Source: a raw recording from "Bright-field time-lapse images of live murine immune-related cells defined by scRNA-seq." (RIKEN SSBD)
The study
The depositors filmed single live mouse cells in bright field, then isolated each with an automated cell picker and assigned its type by single-cell RNA sequencing. One set covers three cell lines; the other, which includes this file, covers primary peripheral blood mononuclear cells (CD4+ T, CD8+ T and B cells).

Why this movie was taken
It is one of many recordings pairing a cell's appearance over time with its sequenced type; it was not chosen for any event. The cell was typed as CD8+ T. Greyscale transmitted light, Nikon Ti2-E, 20x objective, one focal plane; there is no fluorescent marker, and brightness is optical contrast that depends on focus. 30 frames, 1 min apart, 0 to 29 min. The field is 32 x 32 µm, enlarged 4x (bicubic) to 0.08 µm per pixel, so real detail is limited to 0.32 µm pixels. Contrast is fixed; no frames were dropped or averaged. The crop appears re-centred on the cell in each frame (inferred), so travel cannot be read. Any other cell in view is of unknown type. No treatment or stimulus is recorded; medium, temperature and substrate are unknown.

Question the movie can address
What do the outline, surface and internal contrast of this cell look like over 29 min, and do they change?

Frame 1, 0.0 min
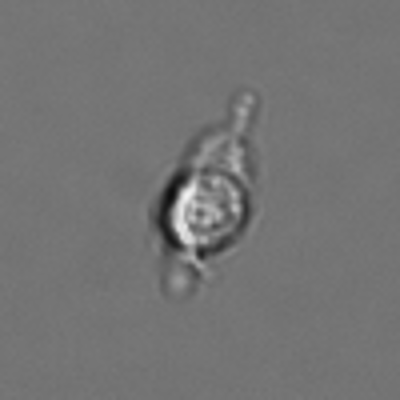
This is a single CD8+ T cell from mouse blood, a small lymphocyte whose nucleus fills most of the body and leaves only a thin shell of cytoplasm. Under the membrane lies an actomyosin cortex. In T cells generally, balanced cortical tension keeps a resting cell round, while local actin polymerisation pushes out a lamella at the front and myosin II contraction gathers a uropod at the rear, allowing the cell to crawl and scan other cells for antigen. No stimulus is recorded, so the movie probes the shape changes this cell makes unprompted.

The cell is already polarised rather than resting and round. Its compact body is about 7 µm across, with mottled internal contrast that probably comes largely from nuclear chromatin and overlying organelles. From one side it extends a thinner, low-contrast cytoplasmic region that narrows into a finger about 3 µm long, so cytoplasm has moved out beyond the nucleus. This could be a front or a trailing uropod; one frame, with travel hidden by re-centring, cannot say which. At the opposite pole sit a short thin process and a blurred round object nearly 3 µm wide, perhaps an out-of-focus bleb, or a platelet or fragment touching the cell. The sharp, intact outline gives no clear sign of death.

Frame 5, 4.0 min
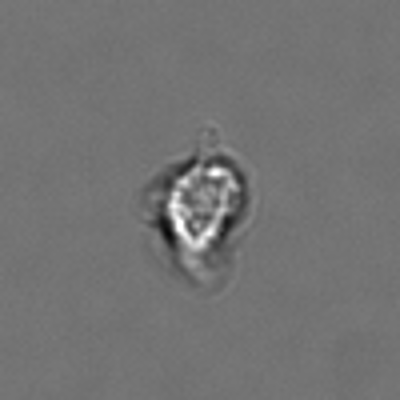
The T cell is crawling, stretching and shortening as it goes, as expected when actin-driven protrusion and myosin II contraction alternate in dominance. Against the faint fixed texture behind it, it advances about 41 µm in 4 min, so travel can be read after all. Crawling naive T cells average about 14 µm/min on ICAM-1 (PMC10562802); passive drift may add to the movement here.

The finger of 0 min lies on the trailing side. At 1 min the cell leads with a tapered point while thin cytoplasm spreads behind. It then becomes pear-shaped, and by 3 min it stretches to about 17 µm, its long process pointing back along its path with granules in the base. These fit vesicles or mitochondria in a uropod; naive mouse CD8+ T cells gather endo-lysosomes there (PMC13503823). The body's bend implies that the nucleus deforms too.

By 4 min the body is about 7 µm again, with a short process behind and a thin veil ahead, probably a lamella. The two-lobed object beside the cell at 3 min lies about 30 µm from the starting point, so it is probably not the earlier round one unless carried along.

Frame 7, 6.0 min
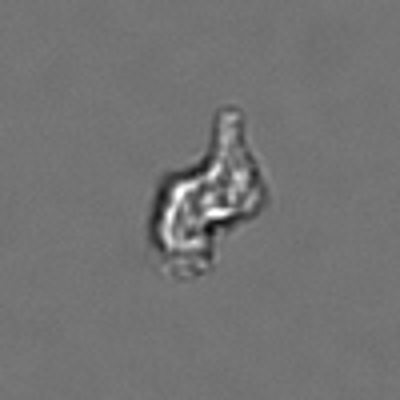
The T cell extends again after its compact phase, so the contraction seen at 4 min was a passing state, and it keeps crawling, about 25 µm in 2 min. At 5 min the body is still compact. Uneven, ruffled membrane gathers around the short process at the rear, probably folds left by retracting cytoplasm, although new actin-driven ruffling is possible, while the veil ahead has shrunk to a blurred lobe.

By 6 min the cell is about 14 µm long and bent into an S, with a blunt trailing process about 2 µm wide and a short, thin frill in front. The body narrows to roughly 3–4 µm beside a sharp notch, so the nucleus is probably bent too; lamin A/C is weak or undetected in peripheral blood lymphocytes (PMC6162537), which would make such a nucleus easy to deform. Uneven cortical contraction or local adhesion could make the bend. The outline also sharpens throughout, so the cell may have partly tipped or flattened into focus.

The process points back along the path in both frames, favouring a uropod there and the veil or frill as the front.

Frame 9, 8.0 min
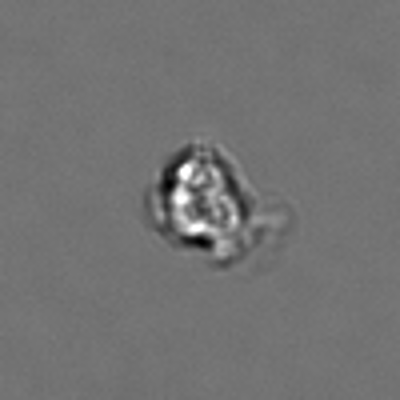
The T cell contracts again, drawing in its long rear process within a minute while spreading thin membrane ahead. By 7 min the process is only a short, thin stub, the S-bend and notch are gone, and the body is a compact block. A mottled oval inside it is probably the nucleus, relaxed back from its bent shape. Myosin II contraction and release of any adhesion at the process could produce so fast a recoil.

At the same time, the small frill gives way to a faint veil about 7 µm wide, probably an actin-rich lamella. By 8 min the veil has become a small lobe and a wispy extension about 3 µm long on one forward flank, while the body is about 8 µm long and the stub is nearly gone.

The cell travels about 22 µm in these 2 min, with stub behind and veil ahead. This fits a crawling T cell whose uropod is hauled in as the front advances, so losing the process does not mean losing polarity.

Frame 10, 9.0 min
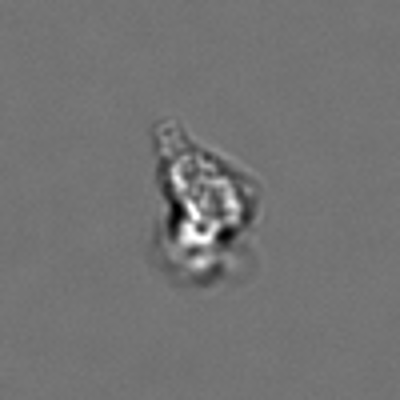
The T cell elongates again, extending at both poles as it turns and advances about 15 µm in one minute. The process that had almost vanished is back at the rear, about 3 µm long and 2 µm wide, with small granular contrast inside, so cytoplasm and perhaps vesicles have entered it. It has swung with the new heading and again points back along the path, as expected of a uropod being towed. T-cell uropods are typically about 3–5 µm long and up to 3 µm wide (PMC2276041).

In front, the small lobe and flank wisp give way to a blurred, rounded lobe with a faint veil beside it, bringing the cell to roughly 13 µm. The body narrows just behind this lobe, probably through local cortical contraction squeezing cytoplasm forward, though a twist of the cell could look similar. The process is sharper than the lobe, so the two ends probably lie at different heights.

Process and veil coexist here, which fits a rear and a front better than two poles taking turns.

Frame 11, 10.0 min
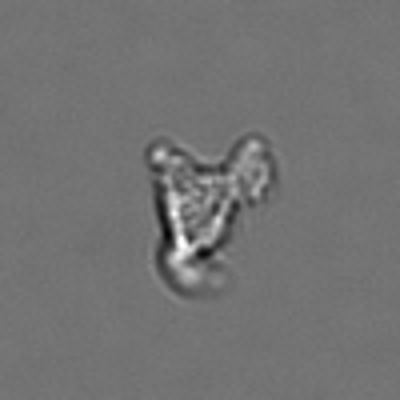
The T cell widens as it crawls, pushing a third projection from a rear flank while the old process and the leading lobe remain. At 9 min this flank carried only a thin ledge of membrane. A minute later it bears a lobe about 5 µm long, with granular contrast inside and a short neck to the body. The texture suggests that cytoplasm and organelles have flowed in, perhaps behind actin-driven spreading or squeezed out by contraction. A small attached cell fragment is less likely, because the outline runs continuously into the lobe.

Meanwhile the old process has shortened into a rounded knob about 2 µm wide. The concave edge between knob and lobe suggests cortex under tension between two extended or adherent points. The leading lobe persists, still blurred, as its veil shrinks, and the body tapers sharply toward it, so the nucleus is probably deformed too.

The cell still advances about 11 µm, and the knob points back along the path to within about 15°. The flank lobe therefore adds a side branch without replacing the front.

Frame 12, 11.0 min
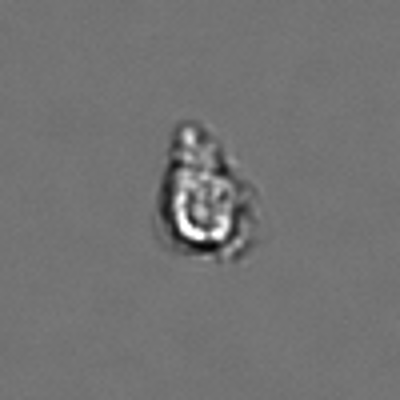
The T cell gathers its three-way shape back into one pear-shaped body with a single granular process trailing behind. Within a minute the blurred leading lobe has gone, leaving a smooth, rounded front, and the large flank lobe is no longer separate. Its cytoplasm has probably drained into the body as myosin II tightened the cortex. The body rounds to about 6 µm, and its stronger rim contrast fits a thicker cell, although a small focus shift could add to it. The nucleus has probably relaxed from its tapered shape too.

The remaining process is about 4 µm long, with granules in a broad base. It may be the old knob refilled, or knob and lobe merged; a one-minute gap cannot separate these. It points back along a path of about 9 µm, so it fits a uropod.

Thin, uneven folds now fringe the forward flank on the side of the former lobe. They are probably new ruffles, although membrane left by retraction remains possible. The flank lobe thus looks like a brief side extension on a cell that kept its heading.

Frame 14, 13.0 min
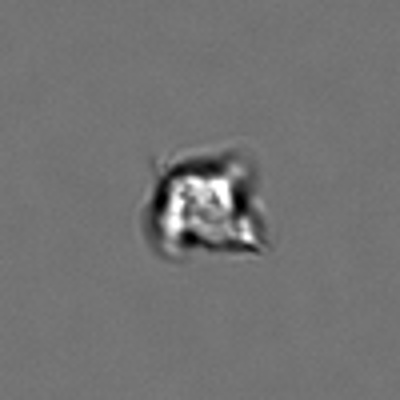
The T cell turns toward its ruffled flank, slowing while it extends that way and then moving its body after the new front. By 12 min it is about 13 µm long, with a rounded, high-contrast end joined to a broad, granular lobe, and it has advanced only about 5 µm in the last minute. The lobe's lower contrast suggests thin, spread cytoplasm. Its position favours active ruffles over retraction remnants in the flank folds at 11 min. The old granular process is no longer distinct, so the rear is being rebuilt as the axis swings.

By 13 min the body has travelled about 12 µm more, roughly in the lobe's direction, and is a block about 8 µm across with a stronger rim. The lobe has shrunk to a sharp point ahead. The body has therefore probably flowed into its own protrusion, with myosin II contracting the rear, rather than the lobe recoiling. A fine spike at the opposite corner points back along the path and may be a retraction fibre. Blurred lobes at the other two corners suggest that the front is not yet narrowed to one site.

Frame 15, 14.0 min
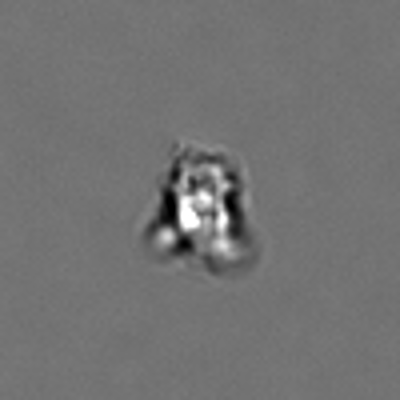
The T cell gives up its block shape for a bell about 11 µm long, narrowing its rear to roughly 5 µm and leading with two rounded lobes as it advances about 8 µm. The sharp corner is gone within a minute. A blurred lobe about 3–4 µm wide now lies near its place, so if the tip was adherent, it has probably let go. The neighbouring corner's faint lobe has become a distinct knob, and the notch between the two suggests cortex contracting between them. They could be pressure-driven blebs or actin-based protrusions, and their blur suggests they lie at another height from the body.

At the trailing end, the thick, smooth rim of 13 min gives way to a thin, uneven, sharply focused edge, with granular contrast behind it. This probably reflects flattened cytoplasm and organelles gathering at the rear, although a tilt of the cell could look similar. A long axis is therefore back, with the lobed end in front. The slow step fits a split front whose two sides have yet to settle on one heading.

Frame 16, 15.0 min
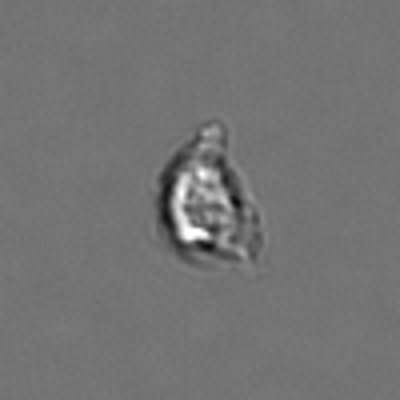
The T cell trades its two-lobed front for a teardrop shape about 12 µm long, with a granular knob trailing and a thin membrane sheet near the leading end. The smaller lobe has been absorbed into a smooth, convex flank within a minute, probably as cortical contraction drove its cytoplasm back. Where the larger lobe lay, a sharply outlined, folded sheet about 2 µm wide now borders the body and ends in a pointed corner. This favours an actin-rich lamella or ruffle over a bleb there, although the lobe may simply have tilted or flattened into focus.

The broad, thin rear of 14 min has narrowed to a knob about 2 µm wide with granular contrast inside. The cell advances about 12 µm in this minute, and the knob points back along the path to within about 15°, as expected of a re-formed uropod opposite a lamella. The mottled interior, probably mostly nucleus, has broadened as the body filled out.

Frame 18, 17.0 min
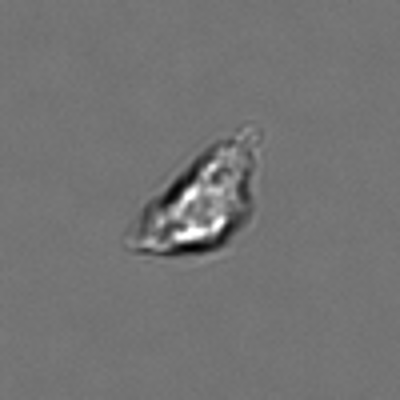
The T cell briefly gathers into a compact oval, then stretches again as it turns, with a small appendage trailing and a thin, pointed sheet in front. At 16 min the body is about 9 by 6.5 µm, and the granular knob has thinned to a pale stub, probably because contraction returned its cytoplasm to the body. A faint veil about 5 µm wide spreads beyond the leading pole, where the folded sheet had been, consistent with a lamella fanning out there.

By 17 min the cell is about 14 µm long. That veil is gone, and a sharply edged, tapering sheet occupies the other corner of the broad end. Small ruffles lay on that flank at 16 min, so a new protrusion probably outcompeted the veil. The path supports this: the cell covers about 21 µm in these 2 min, and its second step turns by about 55° toward the new sheet. The appendage swings to stay behind. A uropod-like rear that persists while competing protrusions steer the front fits well. The mottled interior has lengthened with the body, so the nucleus is probably stretched too.

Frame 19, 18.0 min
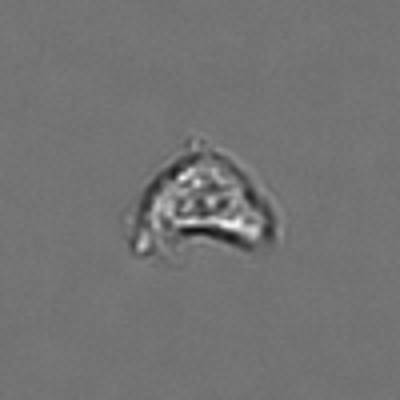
The T cell turns its stretched wedge into a dome within a minute, spreading sideways to about 12 µm while shortening along its line of travel. It still advances about 9 µm, with the concave edge in front and the convex side behind. The concave edge runs between two leading corners, as expected if the front has split and contracting cortex is strung between two extended or adherent points; uneven protrusion at the corners could give the same curve. One corner carries a small knob on a narrow arm, with a faint membrane veil beside it, probably the pointed sheet of 17 min reshaped. The other is a blunt, blurred shoulder, perhaps newly pushed out.

The weaker rim contrast along the convex side and the finely mottled interior suggest that the cell has flattened, although a focus shift could contribute. The nucleus has probably broadened with the body.

A tiny appendage remains at the dome's apex, on the trailing side, so it fits the remnant of the uropod. The crescent is therefore not advancing convex edge first, as some other crawling cells do.

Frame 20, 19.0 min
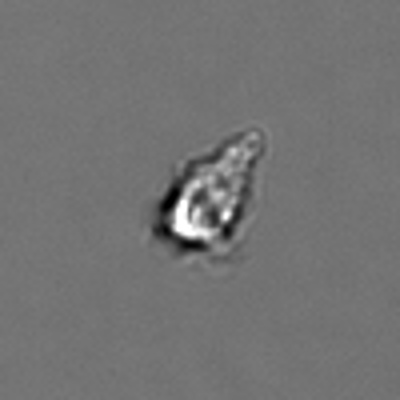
The T cell abandons its sideways spread and gathers into a teardrop about 12 µm long, with a thick, rounded body in front and one tapering, granular process behind. The concave edge and the knob-bearing arm are gone within a minute, as expected if the corners let go and myosin II pulled their cytoplasm inward. The cell advances about 12 µm on a heading turned slightly further toward the knob-bearing side, so that half of the split front may have won. The body has narrowed to about 6 µm, and its much stronger rim contrast at the broad end fits a taller, rounder cell, although a focus shift could add to it.

The process is about 4 µm long, and granules run nearly to its tip, so it carries cytoplasm and probably vesicles. It could be the apex appendage refilled or the blunt shoulder drawn out; the gap hides which. It points back along the path to within about 10°, and a faint veil borders the leading end. The sideways dome was therefore a brief interruption in a front-and-rear polarity that the path never lost.

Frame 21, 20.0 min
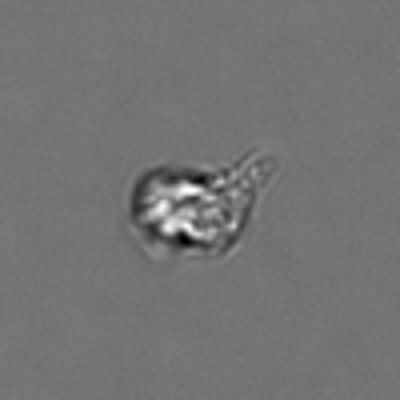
The T cell keeps its granular process this time while the body advances about 11 µm and broadens, as if the bulk of the cell were turning ahead of a retained tail. The process points in nearly the same direction as before, so the whole cell has probably not just swivelled. The body has become an oval about 10 by 7 µm, with a smooth, rounded leading end and a faint, blurred veil on one flank. Actin-driven spreading or cytoplasm pushed forward by contraction could fill that end.

The process is about 3–4 µm long but paler, with sparse granules between thin edges, so some cytoplasm has probably drained into the body or the process has flattened. The thick bright crescent has broken into irregular streaks, consistent with a less domed body and perhaps a folded nucleus, though tilt or focus could contribute.

The process lies behind but about 25–30° off the line of travel. A uropod that persists while the front reshapes is the best reading, with the tail not fully aligned to the path.

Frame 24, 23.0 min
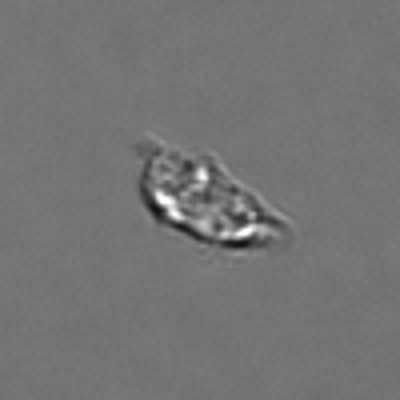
The T cell keeps advancing while its clear process-and-veil shape is first rebuilt and then lost, ending as a half-moon about 15 µm long. At 21 min the process behind broadens into a blunt, granular stub about 4 µm wide, probably as cytoplasm flows back into it, while a blurred veil swells beyond the opposite, leading pole. By 22 min the heading has turned by about 30°, and the body is compact. A smooth finger about 3.5 µm long trails from a granular base, a small pointed corner has formed, and the veil has faded beside a bright knob. Finger and corner may be the two edges of the stub pulled apart, or new protrusions. The 21 to 22 min step is about 20 µm, roughly twice the steps before and after it, and the least certain.

By 23 min the finger and veil are gone as such. The cell tapers at both ends, with a nearly straight, thin edge on one flank and a thick, convex rim on the other, consistent with cortex under tension between two extended or adherent tips. The mottled interior has lengthened, so the nucleus is probably stretched. The half-moon lies obliquely across the path, so its shape alone no longer shows front and rear.

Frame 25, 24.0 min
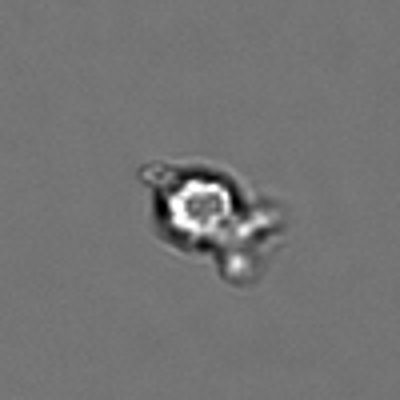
The T cell recoils from its half-moon into a compact body about 7 µm across, leaving small projections at both former tips, and it slows to about 7 µm in this minute as it turns. The straight edge has become convex, as expected if adhesion or tension between the tips was released and myosin II tightened the cortex. A complete, intense rim replaces the one-sided crescent, fitting a taller, more spherical cell that bends light like a lens, although a focus shift could add to it. The small mottled centre is therefore not evidence that the nucleus shrank, though it has probably rounded too.

The rear tip persists as a sharp, granular knob about 2–3 µm long, pointing back along the path to within about 20°. The leading tip gives way to two blurred projections, a rounded lobe about 3 µm wide and a short, forked-off arm. The lobe could be a bleb pushed out by contraction pressure, the arm an actin-based protrusion; both probably lie at another height. The cell thus stays polarised, with a uropod-like knob behind and a split front, even as its body rounds.

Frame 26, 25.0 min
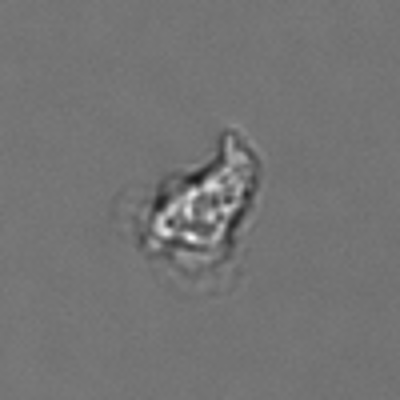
The T cell leaves its rounded state within a minute, elongating into a tapered wedge about 11 µm long whose axis lies roughly across the former knob-to-lobe axis. This is a real turn: the cell speeds up to about 14 µm in the minute, and its heading swings by nearly 50° in the same sense. Cortical tension has probably relaxed unevenly, letting cytoplasm spread again. The intense rim has given way to a thinner edge and a coarsely granular interior, which fits a flatter cell with nucleus, vesicles and perhaps mitochondria now resolved, although focus could contribute.

The old knob, rounded lobe and forked arm are no longer distinct. A faint, scalloped veil about 7 µm wide now fringes the broad leading end, partly where the lobe had been, so the lobe may have flattened into a lamella or been resorbed as new membrane spread. At the trailing end stands a fine spike about 2 µm long, either a retraction fibre or an actin-based protrusion.

The rear structure has been remodelled or has swung round during the turn, while a broad veiled front and a tapered rear are plain again.

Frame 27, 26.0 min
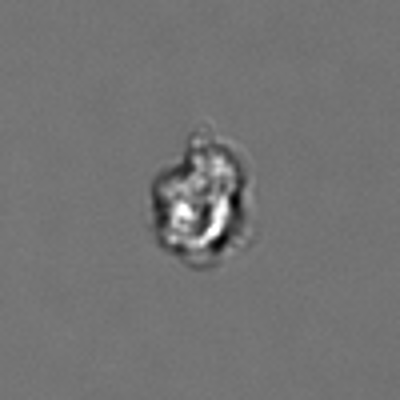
The T cell shortens and thickens again within a minute, drawing its wedge into a compact, notched body about 9 by 7 µm while still advancing about 10 µm. Myosin II contraction probably pulled the spread cytoplasm inward. A thick, intense crescent now lines one flank of the former broad end, fitting a taller, more curved cell there, although tilt or focus could contribute.

The wide, scalloped veil in front has shrunk to a smooth cap about 4 µm across, with a few small ruffles beside it, so the lamella was probably withdrawn, folded back or overtaken by the advancing body. At the rear, a faint knob nearly 2 µm wide replaces the fine spike. It may be the spike retracted and swollen with cytoplasm, which would favour a living protrusion over a bare retraction fibre, or it may be a new bleb.

The granular lobe in front of the knob is set off by a notch, probably local cortical contraction or a fold. Knob behind and cap ahead stay aligned with the path, so polarity survives the contraction.

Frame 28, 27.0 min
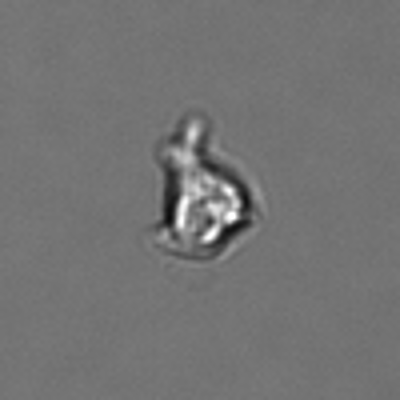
The T cell stretches again along its line of travel, drawing out a forked process at the rear and spreading a thin sheet in front as it advances about 14 µm. Within a minute the faint knob becomes a finger about 3.5 µm long with a short side lobe at its base, and the notched shoulder beside it narrows into a neck. Cortical contraction there may have squeezed cytoplasm into the process, or an adherent tail may have been drawn out as the body moved on. The finger is smoother and more blurred than the body, so it probably holds few organelles and lies at another height; T-cell uropods are often lifted off the surface.

The small cap widens into a sharply edged sheet about 8–9 µm across with pointed corners, probably a lamella regrown by actin polymerisation. The strong rim on both flanks of the body suggests it remains thick over the nucleus.

The finger points back along the path to within about 10°, so one axis, with this finger as its rear, has now held across three frames.

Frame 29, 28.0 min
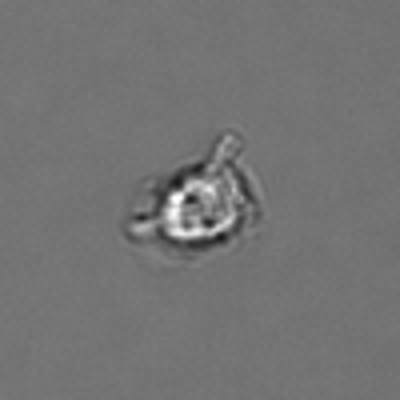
The T cell contracts again, losing most of its broad leading sheet while keeping, or quickly replacing, a finger at the rear, and it still advances about 12 µm. Within a minute the tapered body becomes a dome about 7 µm across with a thick, nearly continuous rim, as expected if myosin II drew spread cytoplasm inward and made the cell taller, although focus could add to it. The nucleus has probably rounded too.

The forked process is now a single, parallel-sided finger about 3 µm long, with its side lobe gone and its base shifted across the body. The body may have swung ahead of a retained finger, or a new one may have formed. It points back to within about 20° of the path, so it still fits a uropod. Its edges are now sharp, so a lifted tail fits less well here.

Where one corner of the sheet lay, a blurred arm about 3 µm long extends from the forward flank beside a faint veil, perhaps a remnant of the sheet or a new protrusion. Heading barely changes, so polarity persists although the shape at the front does not.

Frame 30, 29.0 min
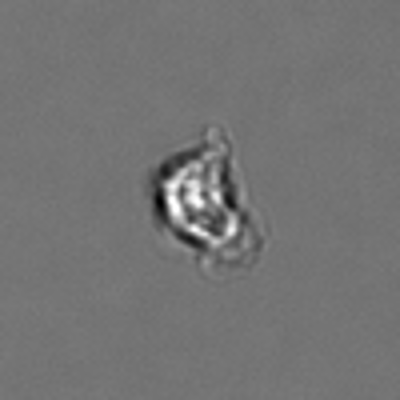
The T cell leaves its dome and bends into a bean about 12 µm long, again with a small stub behind and a thin veil ahead, while advancing about 15 µm. The finger has shrunk within a minute to a blurred stub about 1.5–2 µm long, its cytoplasm probably drained into the body or its tip tilted out of focus. The arm is gone, probably retracted, and a scalloped veil about 6 µm wide fans out from the other side of the leading end, probably a new actin-rich lamella. That jump fits thin protrusions competing for sites along the front.

The body has narrowed to about 5 µm, with a thick, convex rim on one flank and a slightly concave edge on the other. Uneven cortical contraction probably bends it, and the bright, folded interior suggests that the nucleus deforms too.

Stub and veil fit uropod and lamella, and the path agrees. Over 29 min the cell reshapes almost every minute yet ends about 310 µm from its start along a nearly straight path, at about 11 µm per minute. Its polarity therefore outlasts its shapes, although passive drift may add to the distance, and it shows no clear sign of death.

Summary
A crawling CD8+ T cell pushes its front out by actin polymerisation and draws in its rear with myosin II; these roles come from other work, since nothing here is labelled. This cell was already polarised at 0 min, with a 7 µm body and a finger. Against the faint fixed background texture, it then travelled about 310 µm in 29 min, at about 11 µm per minute and nearly straight overall. A short process usually trailed and thin veils or lobes usually led. Meanwhile the shape changed almost every minute: about 17 µm long at 3 min, an S at 6 min, compact by 7–8 min, three-lobed at 10 min, a wedge at 17 min, a dome at 18 min, a half-moon at 23 min, compact at 24 min and a bean at 29 min. The cell slowed most while turning, near 11–12 and 23–24 min. Polarity was remodelled rather than lost, with no clear sign of death.

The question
The movie answers clearly that outline and surface change: the cell ranges from a compact body with a complete rim (24 min) to three-lobed (10 min), wedge-shaped (17 min) and bean-shaped (29 min). Its surface carries changing fingers, knobs, lobes and thin veils, and even the 24 min body bears projections. Internal contrast is answered only partly. It changes from a mottled disc (0 min) to fine texture in the three-lobed form (10 min), a bright ring around a small centre (24 min) and folded streaks (29 min). Cell thickness, tilt and focus all affect this, so it cannot be assigned to the nucleus or organelles. Direction of travel, and so front and rear, can be recovered from the sliding background. How much of the distance is crawling and how much passive drift is not settled, because round, unpolarised cells in other recordings of the set also slide, by about 7–10 µm per minute.

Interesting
1. The process behaves as a uropod. When it is distinct, it points back along the path just travelled, usually within about 20°, and it follows sideways turns. Confidence is high that it trails and moderate that it is a molecular uropod; the half-moon at 23 min and the early spread at 1 min are exceptions in shape. Uncropped tracking with labelled F-actin and a uropod marker such as CD44 or phosphorylated ERM proteins would test it.

2. The cell keeps its course while its front is rebuilt every minute or two, and new sheets or lobes can precede turns toward them (12–13 and 17 min). This suggests competing protrusions steer a persistent rear. The reshaping is certain; its cause is not, since medium, substrate and any chemokine are unknown, and no regular period is established. Filming every few seconds on adhesive and non-adhesive surfaces, with drifting beads as a control and Arp2/3 or myosin II inhibition, could separate crawling, swimming and drift.

3. Mottled interior contrast bends and lengthens with the body (17 and 29 min), suggesting a soft nucleus that recovers within a minute or so. Confidence is moderate for deformation and low for recovery rate, since rounding also changes the optics. A live DNA dye with fast three-dimensional imaging would measure both.

